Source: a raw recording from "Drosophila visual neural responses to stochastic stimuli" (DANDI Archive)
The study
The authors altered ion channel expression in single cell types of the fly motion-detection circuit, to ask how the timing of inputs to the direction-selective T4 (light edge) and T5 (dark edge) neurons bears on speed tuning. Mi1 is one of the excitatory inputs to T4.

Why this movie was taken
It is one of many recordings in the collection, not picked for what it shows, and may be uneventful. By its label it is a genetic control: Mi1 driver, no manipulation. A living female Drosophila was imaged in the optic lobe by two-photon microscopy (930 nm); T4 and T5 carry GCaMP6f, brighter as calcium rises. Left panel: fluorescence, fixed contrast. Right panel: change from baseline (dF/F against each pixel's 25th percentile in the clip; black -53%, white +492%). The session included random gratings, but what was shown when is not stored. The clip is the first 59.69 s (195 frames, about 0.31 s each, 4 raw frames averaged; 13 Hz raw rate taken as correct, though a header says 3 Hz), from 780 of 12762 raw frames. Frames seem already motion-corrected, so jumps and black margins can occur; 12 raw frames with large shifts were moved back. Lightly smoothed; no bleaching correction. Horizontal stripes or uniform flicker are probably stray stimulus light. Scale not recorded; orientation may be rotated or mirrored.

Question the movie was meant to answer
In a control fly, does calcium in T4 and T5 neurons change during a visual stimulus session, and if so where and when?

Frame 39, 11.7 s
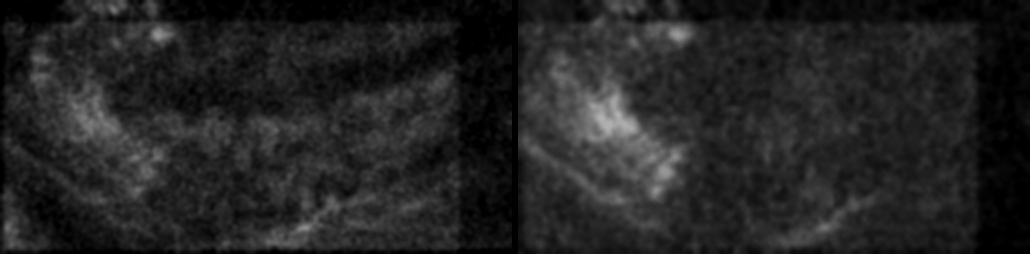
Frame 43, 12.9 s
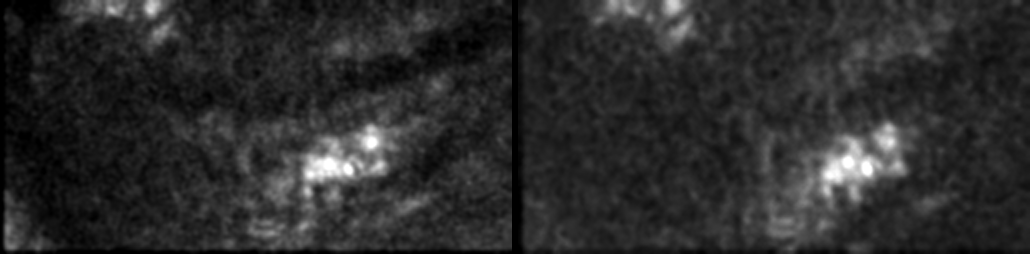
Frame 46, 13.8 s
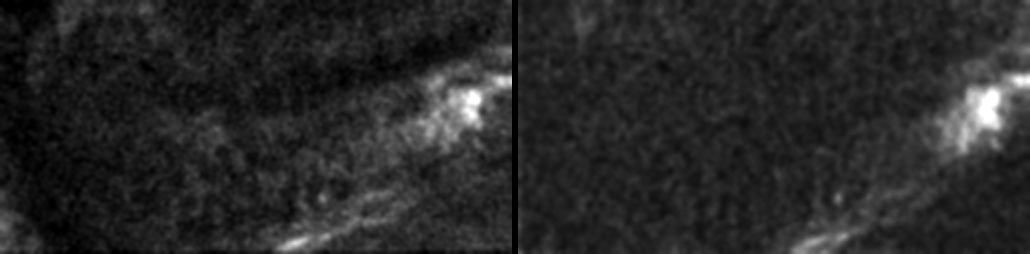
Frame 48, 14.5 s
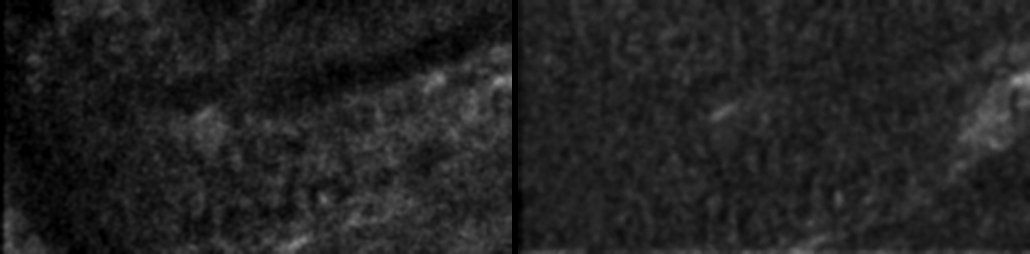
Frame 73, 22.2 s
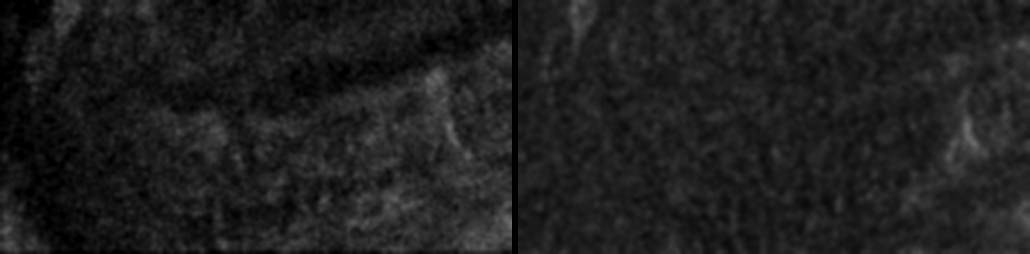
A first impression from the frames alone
Two lower fibre sets seem to divide by light polarity rather than direction, so they may be separate T4 and T5 axon tracts. Seen: the oblique strand below mid-neuropil is active around both waves with rising stray light (10.2, 11.7, 13.5, 32.6, 33.8, 34.8, 35.7, 37.2 s). Around both waves with falling light, the main lower signal is instead the broad corner patch (25.5, 25.8, 45.8 s), followed by oblique fibres near that corner at 47.7-49.8 s. The corner patch is absent at 13.5 and 33.8 s. The pattern holds for both directions, which argues against each fibre simply viewing an earlier or later part of one path. Known: T4 axons come from the medulla and T5 axons from the lobula, while same-direction T4 and T5 share a lobula plate layer. Inference: terminals would sort by direction and the incoming tracts by polarity, so T4 and T5 might be separable here without a second marker. The notes treated the lower structures as one bundle. Only two waves of each polarity are available, and edge movement contributes.

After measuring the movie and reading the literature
Light and dark edges light separate fibre regions
In one fly, a patch below a motion-vision centre answered only darkening edges and a nearby strand mostly brightening edges, in both directions of motion, as known T4 and T5 wiring predicts; the exact pair was not found in the two other control flies.

Three decisive tests could not be run: T4-only or T5-only drivers, an anatomical marker, and the rest of the 12762-frame session. Cell type is therefore inferred. One test that could be run, repetition of the full pattern in other flies, came out against a general claim.

T4 and T5 neurons report moving light and dark edges. Their terminals share direction layers in the lobula plate, but T4 dendrites lie in the deepest medulla layer and T5 dendrites in the first lobula layer. A plane that includes the space below the plate may therefore show polarity sorting there.

In this fly four waves cross the plate, two each way, with stray light rising around the first and third and falling around the second and fourth. With the wave at the same place, the plate is active every time (0.94, 0.86, 1.25, 0.95 dF/F for light, dark, light, dark). The corner answers 2 of 2 dark waves and 0 of 2 light waves (0.02, 1.15, -0.02, 1.13). The low strand favours light (1.14, 0.35, 0.63, 0.25). This speaks against each structure simply viewing a different moment of the sweep. The corner result survives without registration or stray-light subtraction. Across lower pixels, polarity preference in one direction predicts the other (r=0.71); in the plate it does not (r=0.13) and direction is more consistent.

The first account needs trimming. The strand is mixed: its middle stretch peaks on a dark wave, where an active stalk crosses it. Without stray-light subtraction its preference on the second light wave is only about 1.4 fold. The fibres beside the corner are not dark-only. A strand-side peak at 9.8 s comes before the wave and is unexplained, and the third light increase drives the strand weakly. The corner is broad rather than fibrous, so T5 dendrites in lobula layer 1 are at least as likely as a T5 tract.

In five other flies, with differing planes, lower-region polarity is consistent across directions in four, but three of those keep it in the upper region too. None shows the full contrast. The exact pair is absent from both controls; a weak dark-preferring corner appears in one slowpoke fly.

The source paper could not be opened. Polarity of T4 and T5, their separate bundles and sheets, and assigning mixed recordings by edge polarity are published. What remains is a one-fly functional picture that anatomy predicts: mostly real, modest and expected.

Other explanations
1. Path position: each fibre views a different part of the sweep. Against: corner and strand swap at the same lobula-plate wave position in both directions. About 0.04.
2. Tissue shift or focus. Against: shifts of 0-2 px, stable baseline, small shift sensitivity. A z-shift cannot be fully excluded. About 0.03.
3. Stray light. Against for the corner: it brightens while light falls, briefly and locally, with or without subtraction. It can inflate the strand's light preference somewhat: without subtraction the dark responses are 0.57 and 0.61. Under 0.02 for the corner.
4. Sampling: the strand holds few axons of mixed type, so its light preference may depend on which fibres the plane cuts or on unknown stimulus differences. For: mixed middle stretch, weak third light increase, the 9.8 s peak, no repeat of the pair. About 0.1.
5. The corner is a cell-body or cell-body-fibre region. Not excluded; it changes the compartment name, not the polarity result.

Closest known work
Nearest: PMC6797552 (opened in passages). EM of the second chiasm: T4 fibres run in medulla bundles and T5 fibres in lobula-lobula plate sheets, loosely separated by glia. Same: anatomical basis for separate routes. Differs: no activity.
PMC8769539 (opened in passages): records T4/T5 terminals together and assigns them to T4 or T5 by ON or OFF edge responses. Same: separation without a second marker. Differs: at terminals, not incoming regions.
PMC7069908 (opened in passages): review of Maisak et al. 2013; T4 answers ON edges, T5 OFF edges, with type-specific drivers. Differs: no in-plane map of fibres in the passages read.
PMC5582866 (opened in passages): ON and OFF edges measured in one T4/T5 driver; gives dendrite locations. Differs: no fibre map in the passages read.
PMC5047565 (opened in passages): terminals and direction layers; no polarity map in the passages read.
Left as new: only a functional view, in one fly, of polarity-sorted regions below the lobula plate.

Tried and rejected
Shift or focus; stray light for the corner; path position; the strand as a clean light-only tract (rejected); corner-side oblique fibres as dark-only (rejected); exact pair in the two controls (not found); polarity-below, direction-above as a general rule in this dataset (not upheld: 0 of 5 other movies). Searches for functional imaging of T4 and T5 chiasm fibres gave no direct match.
Averaging and excerpting: 4-frame averaging blurs timing by about 0.3 s but cannot produce a reversal of polarity lasting several frames. A single plane can merge neighbouring fibres, which probably explains part of the mixed strand. The per-clip baseline affects dF/F size, not which waves drive the corner. The 60 s excerpt limits the test to two waves per polarity.

